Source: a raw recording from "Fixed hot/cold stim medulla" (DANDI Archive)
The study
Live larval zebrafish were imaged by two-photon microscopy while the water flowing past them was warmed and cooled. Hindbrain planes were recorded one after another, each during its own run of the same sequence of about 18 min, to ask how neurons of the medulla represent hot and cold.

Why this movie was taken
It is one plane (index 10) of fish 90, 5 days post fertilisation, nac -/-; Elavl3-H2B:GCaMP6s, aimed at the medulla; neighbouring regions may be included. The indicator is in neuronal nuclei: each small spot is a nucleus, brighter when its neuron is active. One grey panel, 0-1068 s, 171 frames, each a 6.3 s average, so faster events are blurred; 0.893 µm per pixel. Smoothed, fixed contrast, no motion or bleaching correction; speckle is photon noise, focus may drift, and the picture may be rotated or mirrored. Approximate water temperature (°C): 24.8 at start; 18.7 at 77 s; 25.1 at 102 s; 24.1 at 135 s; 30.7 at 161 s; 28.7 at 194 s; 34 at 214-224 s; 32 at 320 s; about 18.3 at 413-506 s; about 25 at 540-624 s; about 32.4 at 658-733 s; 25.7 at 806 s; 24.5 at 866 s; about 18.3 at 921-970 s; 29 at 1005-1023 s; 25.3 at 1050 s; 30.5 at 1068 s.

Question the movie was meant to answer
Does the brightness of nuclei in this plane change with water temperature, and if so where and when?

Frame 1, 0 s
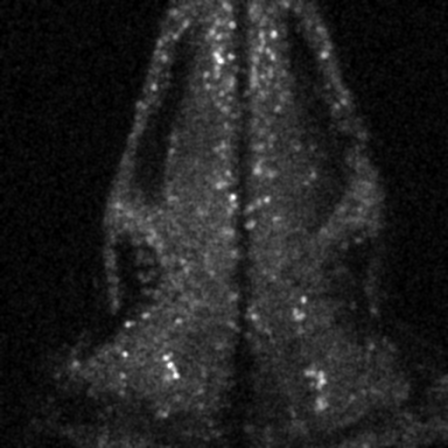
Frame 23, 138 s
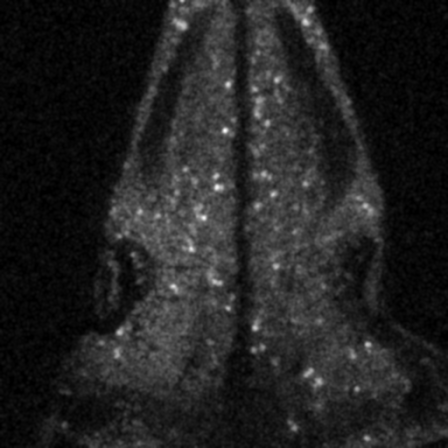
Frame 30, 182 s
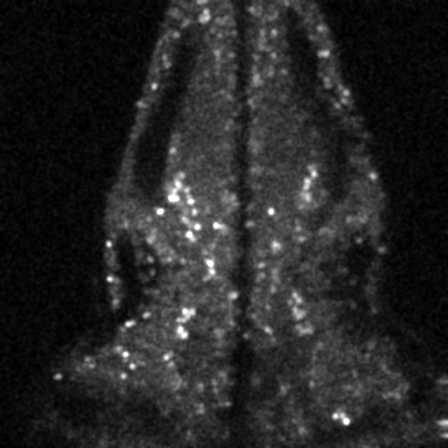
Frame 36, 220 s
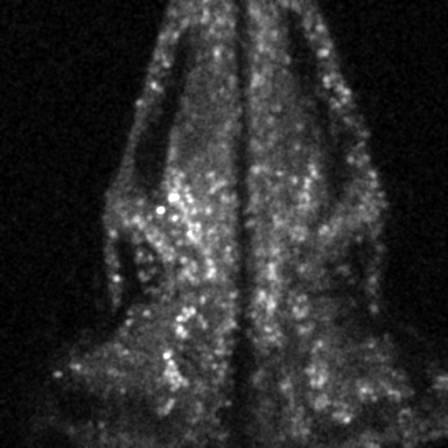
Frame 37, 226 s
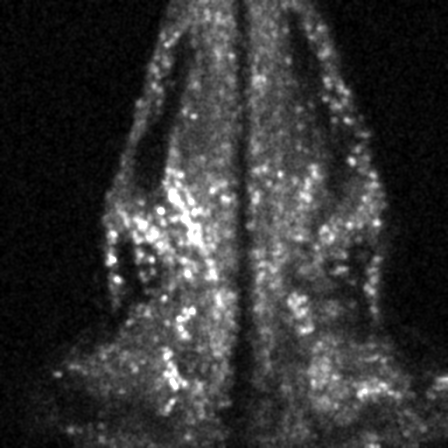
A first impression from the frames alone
A heat-active strand recurs in every warm period and is always stronger on the same side. Seen: the strand is dim at 119-151 s, strong at 182-302 s, gone by 364 s, dim in cold and at 25 °C, strong again at 666-760 s, and back at 1037-1068 s. A smaller partner group lights opposite it (182, 295-333, 666-678, 1068 s). The imbalance is the same in all three warmings. Inference: this is a lateralised heat channel, or both sides respond equally but the plane is tilted or heating is unequal. The earlier summary reports the same imbalance in three other planes of this fish, which makes simple tilt less likely.

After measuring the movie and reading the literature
Tilted plane confounds a one-sided heat response
Nuclei in this fish larva's hindbrain brighten with warmth more on one side of the image, but the image plane is clearly tilted, which can account for the front strand; for the rear strand the cause is still open.

Tests that went against the simple tilt account come first. In the posterior strand, nuclei left of plane 10 exceed those right of planes 7 and 8 in 4 of 4 comparisons (right/left 0.24-0.54). Anterior nuclei lean left within planes in 7 of 8 comparisons, and left of plane 8 still exceeds right of plane 7 in the second warming (0.73, 0.55-0.99). Full three-dimensional matching, reversed flow and behaviour could not be tested.

What is seen: warming lights nuclei on both sides of plane 10, and window means are larger on the picture-left in 8 of 8. The anterior strand is quiet at 119-151 s, in cold and at 25 °C, and returns by 1037 s. The word 'always' fails: the posterior strand is larger on the right in several frames. At nucleus level plane 10's imbalance has a consistent direction, but its intervals touch or cross equality.

The first reader judged tilt unlikely because other planes share the imbalance. In raw brightness change they do, 4 of 4 in the anterior strand. In dF/F only plane 10 is clearly left, and the posterior strand is right-stronger in planes 7 and 8. The right side is also dimmer, about 70% of left baseline in plane 10, which inflates the visible difference.

Tilt itself is directly shown. In 24-25 °C images, mirrored left halves of planes 8, 10 and 13 match the right half of a lower-index plane better than their own in 15 of 15 area tests, including the rim outside the heat strands. The offset is about 2-4 planes. Comparing anterior nuclei two or three planes apart gives right/left 1.07-1.98 in 6 of 6 comparisons, with the interval above 1 in two. The left advantage in the anterior strand is therefore not evidence for a lateralised channel.

What is untested is cause. That tilt produces the imbalance is inferred, likely for the anterior strand (about 0.75) and open for the posterior one (about 0.5). The posterior strand could peak in the right side of plane 9, which was not available, or differ truly between sides.

This covers one fish and four planes. Two other fish show no left excess, without depth matching. Averaging and gamma cannot create a side difference, but excerpting one tilted plane can. No paper on this dataset was found; the nearest opened, PMC12151342, concerns thermal processing with swim feedback, and the passages searched report no lateralised strand. Nothing new is established.

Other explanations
Lateralised heat channel: a fixed side gain predicts the same leading side at all depths. Against: the anterior advantage is absent or reversed in 6 of 6 pairs two or three planes apart, and the posterior sign changes by plane. For: posterior left plane 10 exceeds right planes 7 and 8 in 4 of 4 comparisons. About 0.1; not excluded for the posterior strand.
Posterior strand peaking at an unsampled right plane (index 9): would explain the posterior result under tilt. Untested, because that plane was not available.
Unequal heating or flow: predicts one uniform side gain. Against: sign change by plane. Flow direction is not recorded. About 0.05.
Dim right side (optical loss or expression): shown, baseline right about 0.70 of left in plane 10; it raises the raw index from 0.17 (dF/F) to 0.34. Contributor, and why raw images look left-stronger in 4 of 4 planes. Incomplete background subtraction could also bias dF/F; not tested.
Motion or focus drift: up to 5.6 px; in-plane drift corrected, focus drift not measurable.
Whole-field flashes (for example 226, 276, 691-697, 748 s), perhaps movement: ride on both strands; behaviour not recorded, not removed from the window means.

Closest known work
Nearest opened: PMC12151342 (Sensorimotor integration enhances temperature stimulus processing; searched passages only). Same: larval zebrafish and temperature processing. Different: laser heating with swim feedback; the words hemisphere, asymmetr, medulla and hindbrain gave no passage on a lateralised heat strand. What is left as new: nothing established; the heat response is the dataset's own subject and the side difference is confounded by tilt.
PMC10611468 (thermosensory thalamus review; opened by word search): no match for zebrafish or hindbrain.
PMC3674334 (opened): two-photon imaging in larvae, no match for temperature or heat.
PMC7054361 (abstract only): lateralised motor behaviour from forebrain neurons, not heat.

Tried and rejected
A check failed on a library argument; rerun as a check. My first report said the side advantage disappears or reverses at matched depth; the added nucleus test supports this only for the anterior strand in pairs two or three planes apart, so it was narrowed. The offset scan is weak because the planes compared change with offset. Plane 13 right could not be matched to a higher-index left plane. Tests that could not be run: full volume registration, reversed flow, behaviour, and known mounting tilt. Fish 89 and 71 are a coarse check only.
Processing: 6.3 s averaging, smoothing and fixed gamma act on both sides alike and cannot make a side difference; clipping (0.05%) would slightly hide it. Smoothing differs between planes (0.8 px in 7, 1.3 px in 8, 10, 13), which slightly affects cross-plane matching. Showing a single tilted plane can produce the apparent imbalance.

